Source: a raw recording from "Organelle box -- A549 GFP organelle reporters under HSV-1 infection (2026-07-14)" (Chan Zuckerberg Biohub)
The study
Live A549 human lung adenocarcinoma cells, each well carrying one GFP-tagged organelle marker, are left uninfected or infected with mCherry-tagged herpes simplex virus 1 (HSV-1) at MOI 3 and filmed on a spinning-disk confocal.

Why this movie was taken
It is one field of well B2, an uninfected control; the collection allows organelle markers to be compared with and without infection. Four panels show the same field. Top left: GFP, listed as EDC4 (a P-body marker); the name is doubtful, because the pattern matches ATG101 (autophagosome formation sites) on the archive's other plates, so two lines may have been swapped. Top right: label-free phase, one plane. Bottom left: viral mCherry, which would fill infected cells, one plane. Bottom right: Hoechst (DNA), one plane. Seven frames, at 0, 3, 6, 9, 12, 15 and 18 h after virus was added to the infected wells; 0.351 µm per pixel. GFP is a maximum projection that may not span the whole cell depth. Fluorescence is shown with gamma 0.7 and fixed contrast, and the brightest parts can saturate. Bleaching, drift and focus are not corrected. Cells can move, divide or detach unseen between frames.

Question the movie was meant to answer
Without virus, how do the GFP marker's distribution, the cells and their nuclei look over 18 h, and does anything change?

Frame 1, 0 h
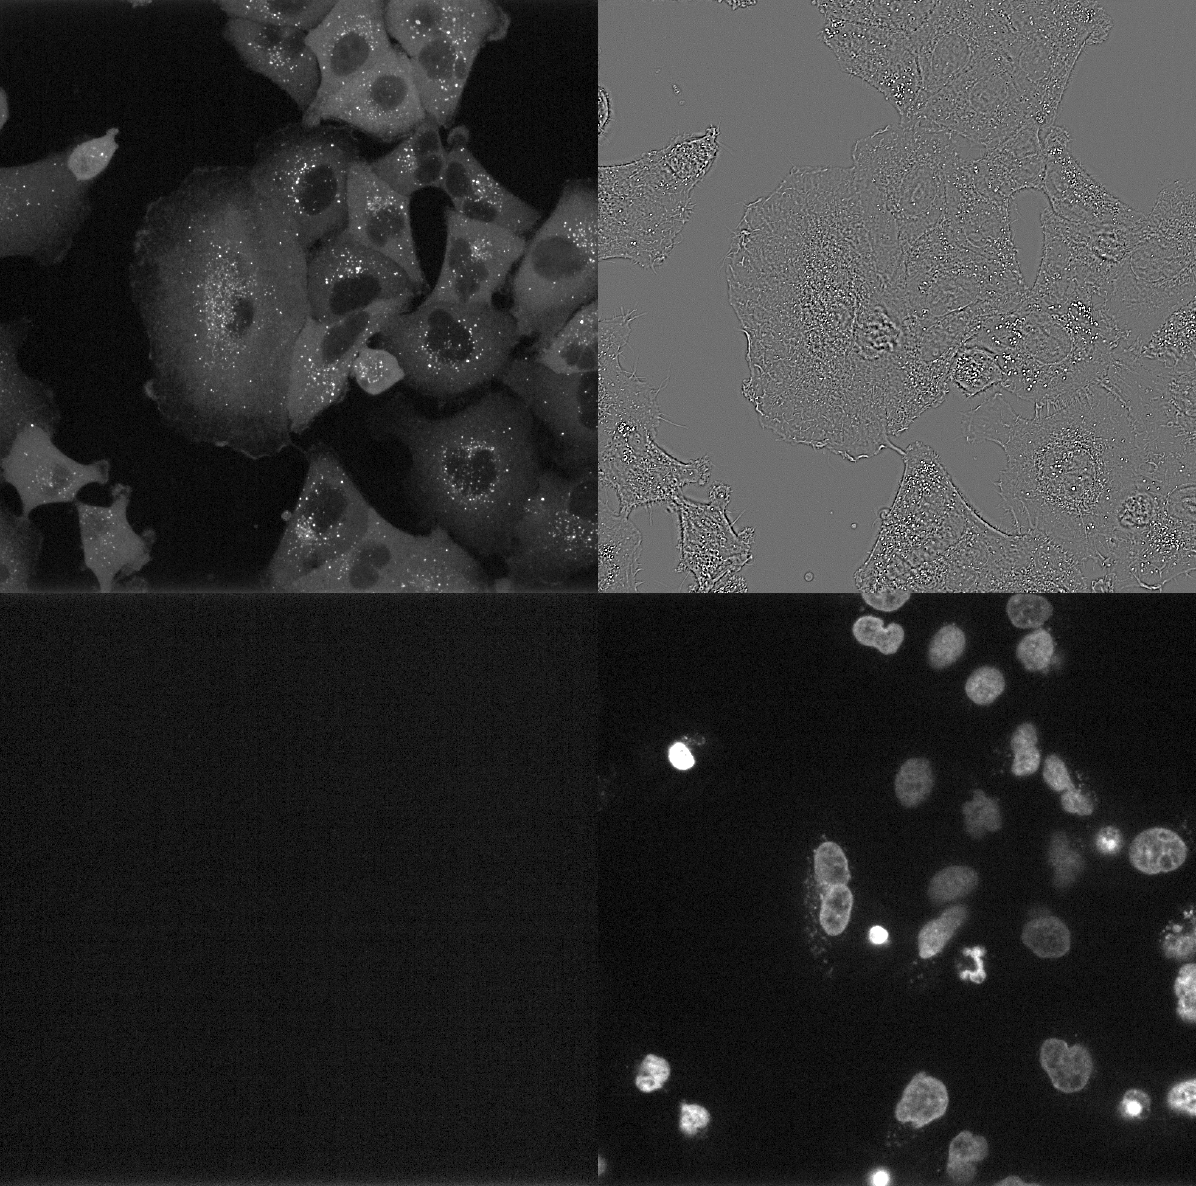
These are A549 lung adenocarcinoma cells, an epithelial-derived line that spreads in flat, motile islands. If the GFP marker is EDC4, its puncta are P-bodies, where mRNA-decapping factors condense with repressed transcripts. If it is ATG101, part of the ULK1 complex (PMC12187132), they would be sites where autophagosomes begin. Both proteins exchange between a cytosolic pool and local assemblies, and HSV-1 infection could disturb either. This uninfected well shows how far marker, cells and nuclei drift on their own.

At the start, most cells are attached and spread, and the absence of viral mCherry fits an uninfected control. GFP fills the cytosol, is largely excluded from nuclei, and gathers into many small puncta, often crowded beside or around the nucleus. The broadest cell carries its cluster alongside two abutting nuclei, so it is probably binucleate. This juxtanuclear crowding would suit a membrane-associated autophagy marker, but does not settle its identity.

The culture is already uneven. Several nuclei are lobed, as is common in cancer lines. One small cell at the left margin has very bright, compact DNA, suggesting death without virus; two small angular cells at the lower left have bright but less shrunken nuclei, which could equally mean recent division or poor attachment. One compact GFP-bright cell holds condensed, irregular chromatin, either dying or possibly mitotic. Compact DNA bodies lacking matching GFP are probably cell remnants. Faint cytoplasmic Hoechst specks could be dye in lysosomes or mitochondrial DNA.

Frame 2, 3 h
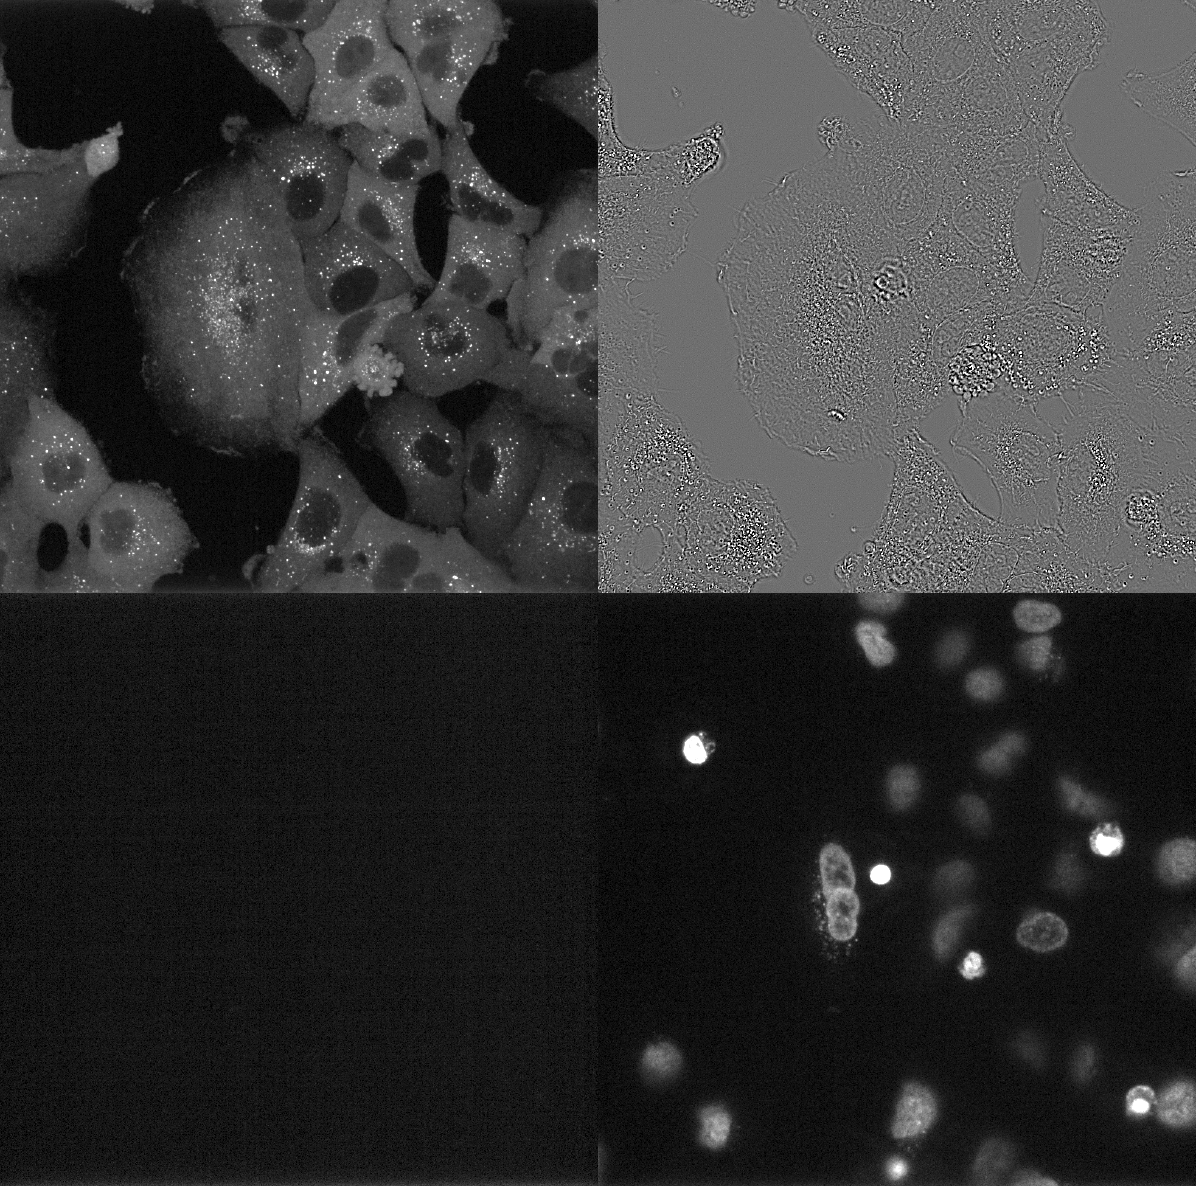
Without virus, the culture is both growing and losing cells. The broad, GFP-dim cell that had a single heart-shaped nucleus has been replaced by two adjoining, similarly dim cells with one nucleus each and a continuous boundary between them, so it probably divided between frames, though a neighbour moving in is possible. Both cells have puncta beside their nuclei, so if they are sisters, the assemblies persisted through division or re-formed within 3 h. The two small, angular cells at the lower left have spread into flat cells with clear nuclei and more distinct puncta; they were probably recent daughters or loosely attached cells.

The compact GFP-bright cell is now covered in grape-like blebs over clumped chromatin. This favours dying, probably by apoptosis, as actomyosin contraction pushes the membrane outward, but mitotic cells can also bleb (PMC4632591), so the earlier doubt remains.

Elsewhere the juxtanuclear puncta persist, and the binucleate cell keeps its cluster. Cytosolic GFP in the giant and upper cells is about a fifth brighter than at 0 h; many nuclei are dimmer and blurred from lost focus in the same frame, so neither change need be biological. Viral mCherry remains absent.

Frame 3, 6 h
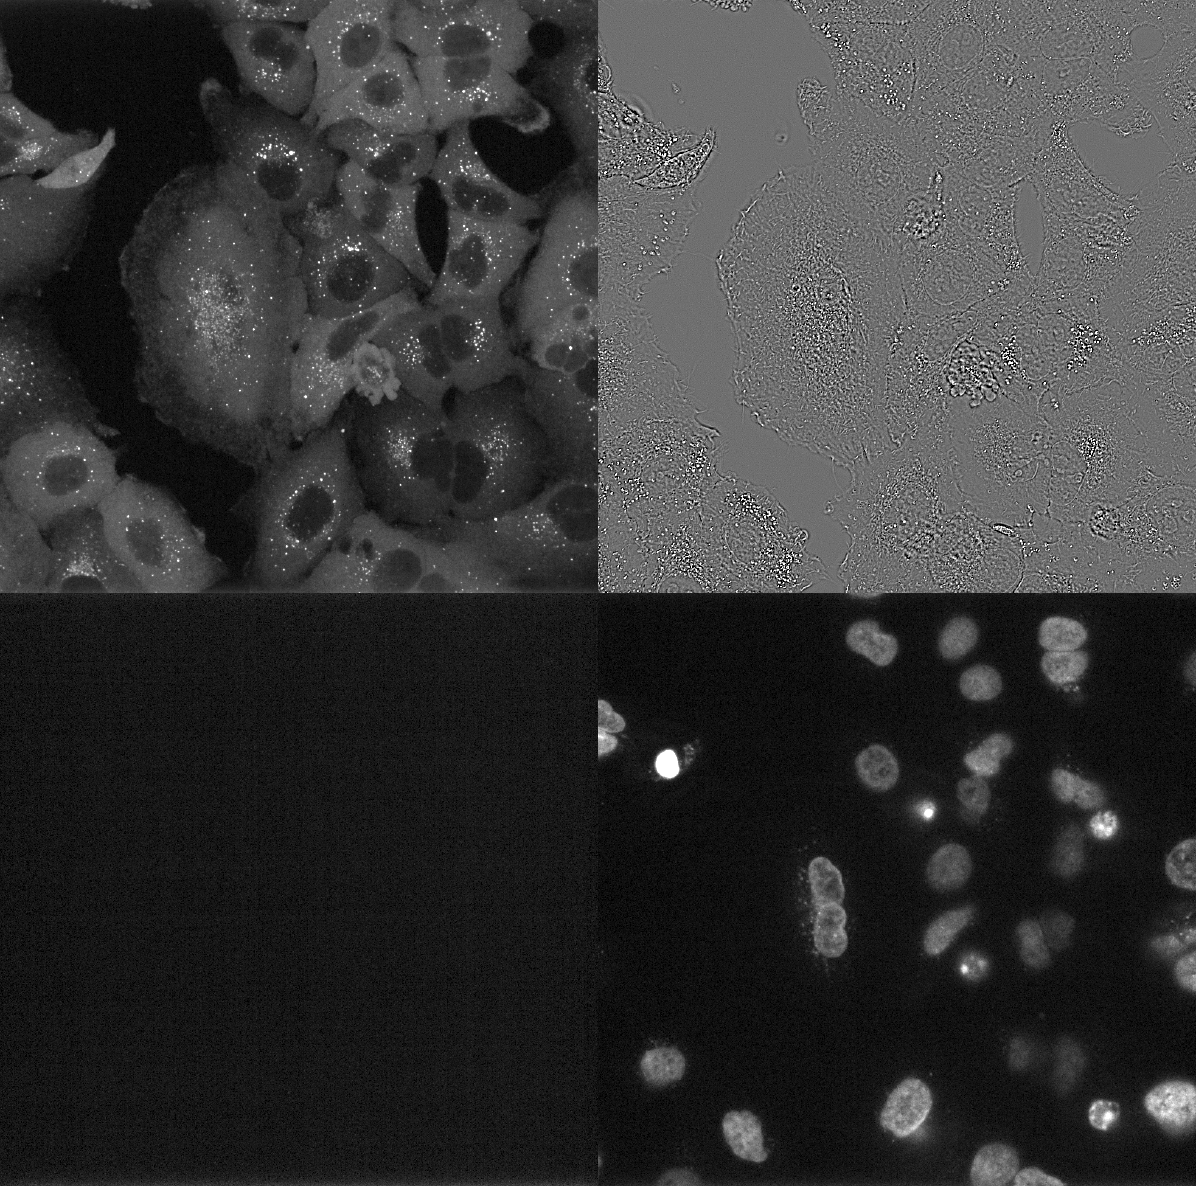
Without virus, the cells keep spreading into open space, and no division is clear in this interval. Uncovered area falls from about 24% to 15% of the field, helped by cells moving in at the margins. The rounded cell beside the dying one now shows two abutting nuclei with puncta on their outer sides, but probably did not gain one: at 3 h a second, out-of-focus nucleus already lay partly behind the sharp one. The two have come side by side, and the puncta that ringed them have gathered into two clusters, perhaps around separate organising centres. This is either one binucleate cell or two closely apposed cells. The dim pair below shows a similar pattern, nuclei pressed together and puncta facing away; because a continuous boundary separated their bodies at 3 h, they are more likely sisters in contact than one binucleate cell.

The blebbing cell keeps its GFP while its blebs have partly collapsed, so its membrane is probably still intact. Its chromatin appears as a weak haze with a dense spot, which may be loss of focus in a tall cell rather than DNA degradation. The small cell at the left margin has stretched out and keeps bright cytosolic GFP despite compact DNA, so its membrane too is probably intact.

The giant binucleate cell keeps its central puncta. Viral mCherry remains absent, and many nuclei look normal again, confirming that their earlier dimness was lost focus.

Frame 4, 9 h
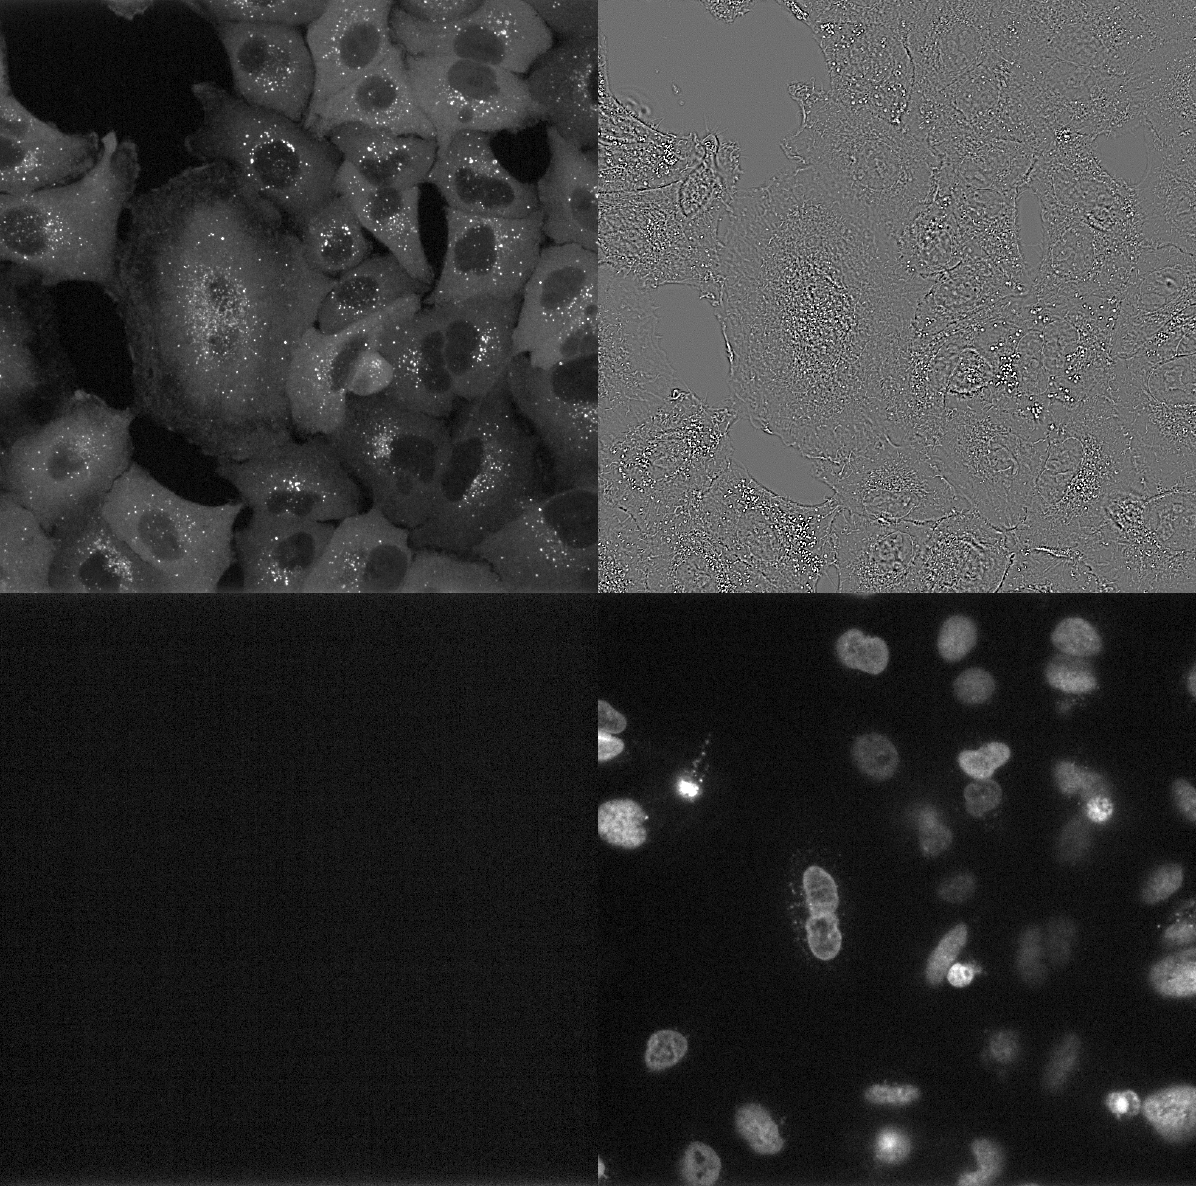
The uninfected culture is still proliferating and closing its gaps. Below the giant cell, one cell with a large oval nucleus has been replaced by two with smaller nuclei, so it probably divided between frames. The same is likely for the cell to the giant's right, where two smaller nuclei now sit in separate bodies, each with puncta. The dim pair's nuclei have moved apart with a boundary between them, which supports two sister cells.

At the left margin, the small dying cell has lost its bright cytosolic GFP and its DNA has shrunk to an irregular clump about half its former area, although phase contrast still shows an outlined body there. Its membrane has probably now failed, though engulfment by the cell spreading beneath it is possible. The blebbing cell has become a smooth, rounded body that keeps its GFP over compact, bright chromatin, so it has retracted its blebs without losing its contents.

Juxtanuclear puncta persist, the giant cell stays binucleate, and viral mCherry remains absent.

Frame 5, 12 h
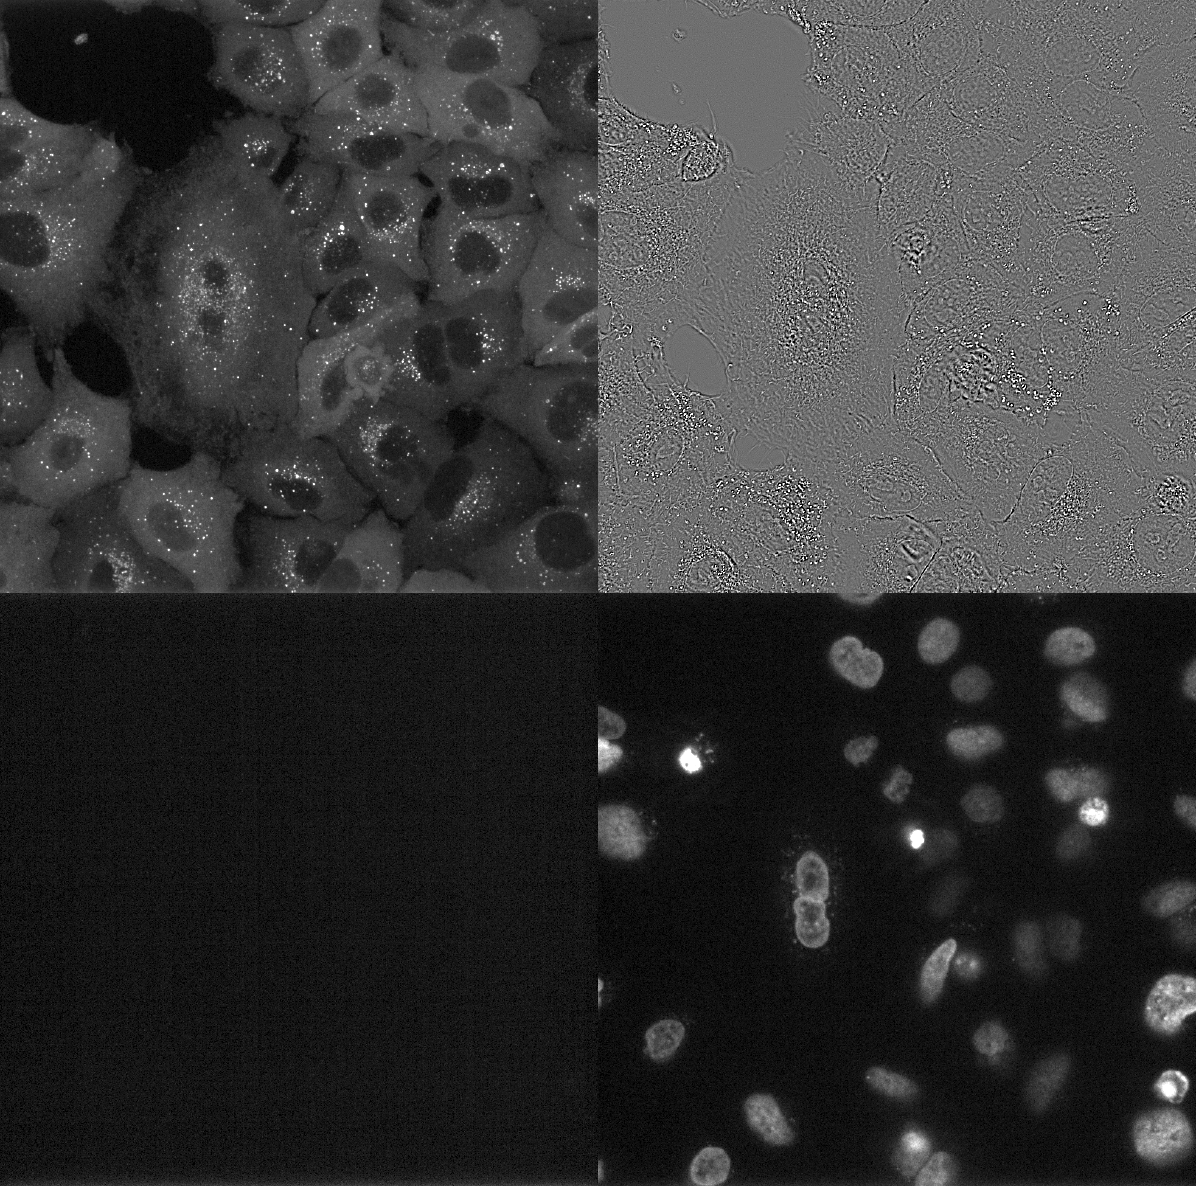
The uninfected culture is still dividing. Above the giant cell, one cell with a single oval nucleus has been replaced by two small cells with compact, irregular nuclei, so it probably divided shortly before this frame and its daughters have not fully respread. Both already contain puncta, so the assemblies were either inherited or quickly rebuilt.

The compact body that was smooth at 9 h is again fringed with blebs, in phase as well as GFP. It still holds GFP and central puncta, only modestly dimmer than before, so its membrane has probably not failed. Its DNA is dimmer with a few dense spots, as when it last blebbed, which may mean that the chromatin sits out of focus. Renewed blebbing implies that its actomyosin cortex can still contract, which suits a drawn-out death or a cell stalled in mitosis better than secondary necrosis. A compact, very bright DNA body now sits beside an intact, puncta-bearing cell; it may be an older remnant coming into focus rather than a new death.

The giant cell and its left neighbour have spread together, closing much of the gap between them. The giant cell remains binucleate, juxtanuclear puncta persist, and viral mCherry remains absent.

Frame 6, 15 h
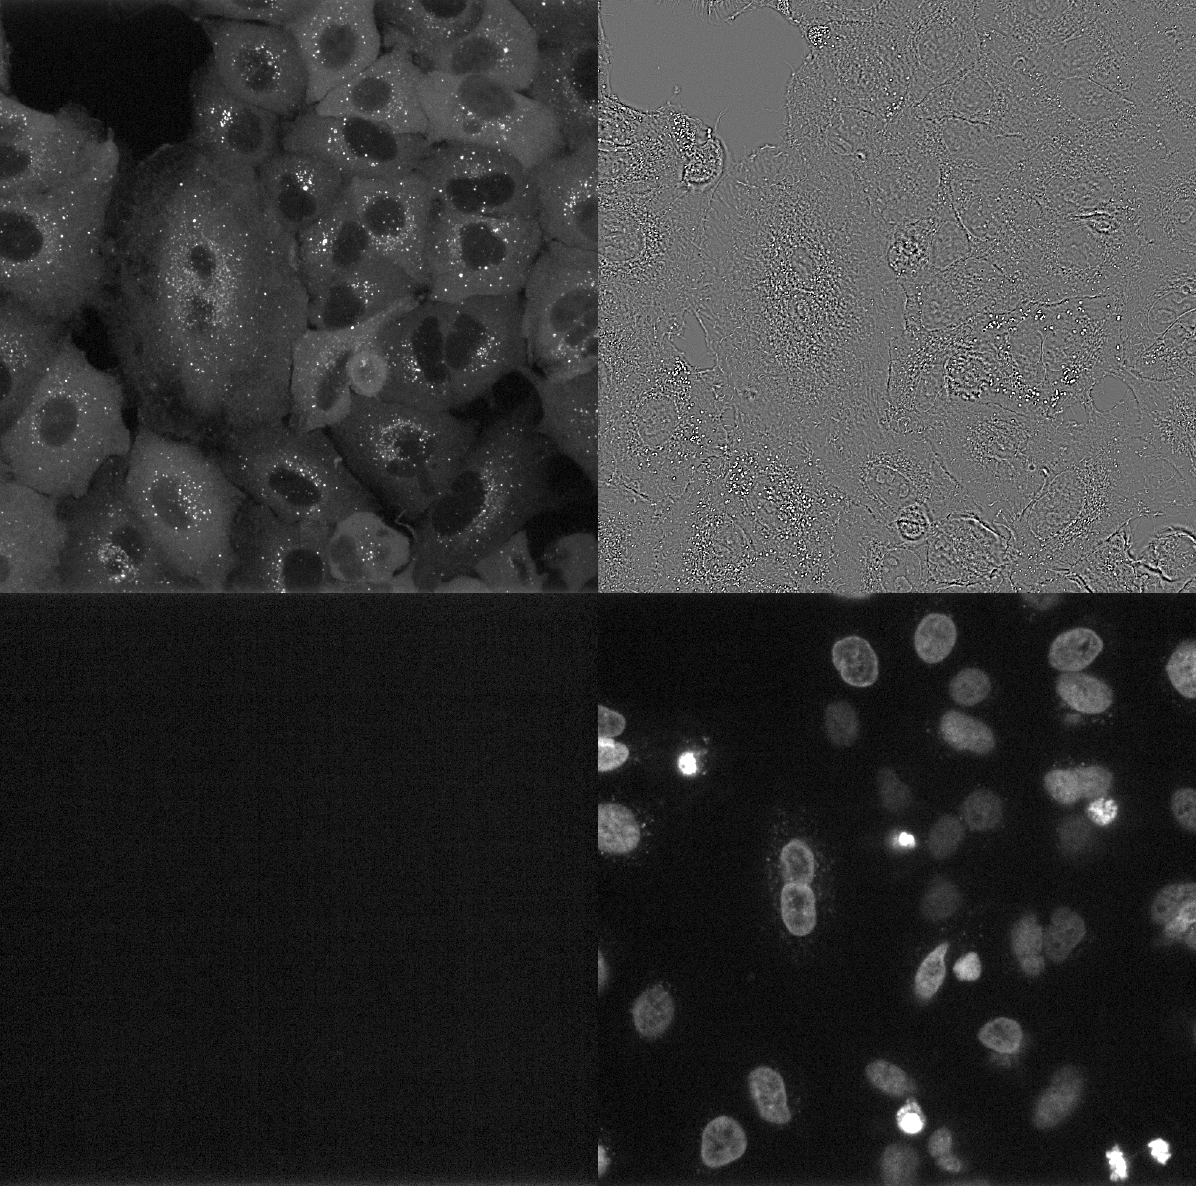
The uninfected culture is still dividing. At the lower right, a cell with one large nucleus has been replaced by two small, separate bodies, each with condensed, irregular DNA, about 15 µm apart. These are probably sisters just leaving mitosis, before their chromatin opens, although the dead body nearby has also disappeared and one mass could be its remnant. Gaps have opened around them, as expected if the parent rounded up and pulled inward. A neighbour with a kidney-shaped nucleus also left that spot. Near the bottom, another cell has drawn into a rounded shape, but its lobed nucleus is not condensed, so it need not be entering mitosis.

The two cells above the giant have respread, with larger, smoother nuclei and puncta clustered beside them, which supports the recent division and shows interphase organisation returning within 3 h.

The formerly blebbing cell is again a smooth, compact, GFP-containing body with dense DNA. Its blebs therefore come and go while its contents are retained, so its membrane is probably still sealed.

The giant cell stays binucleate and nearby gaps narrow. Juxtanuclear puncta persist, and viral mCherry remains absent.

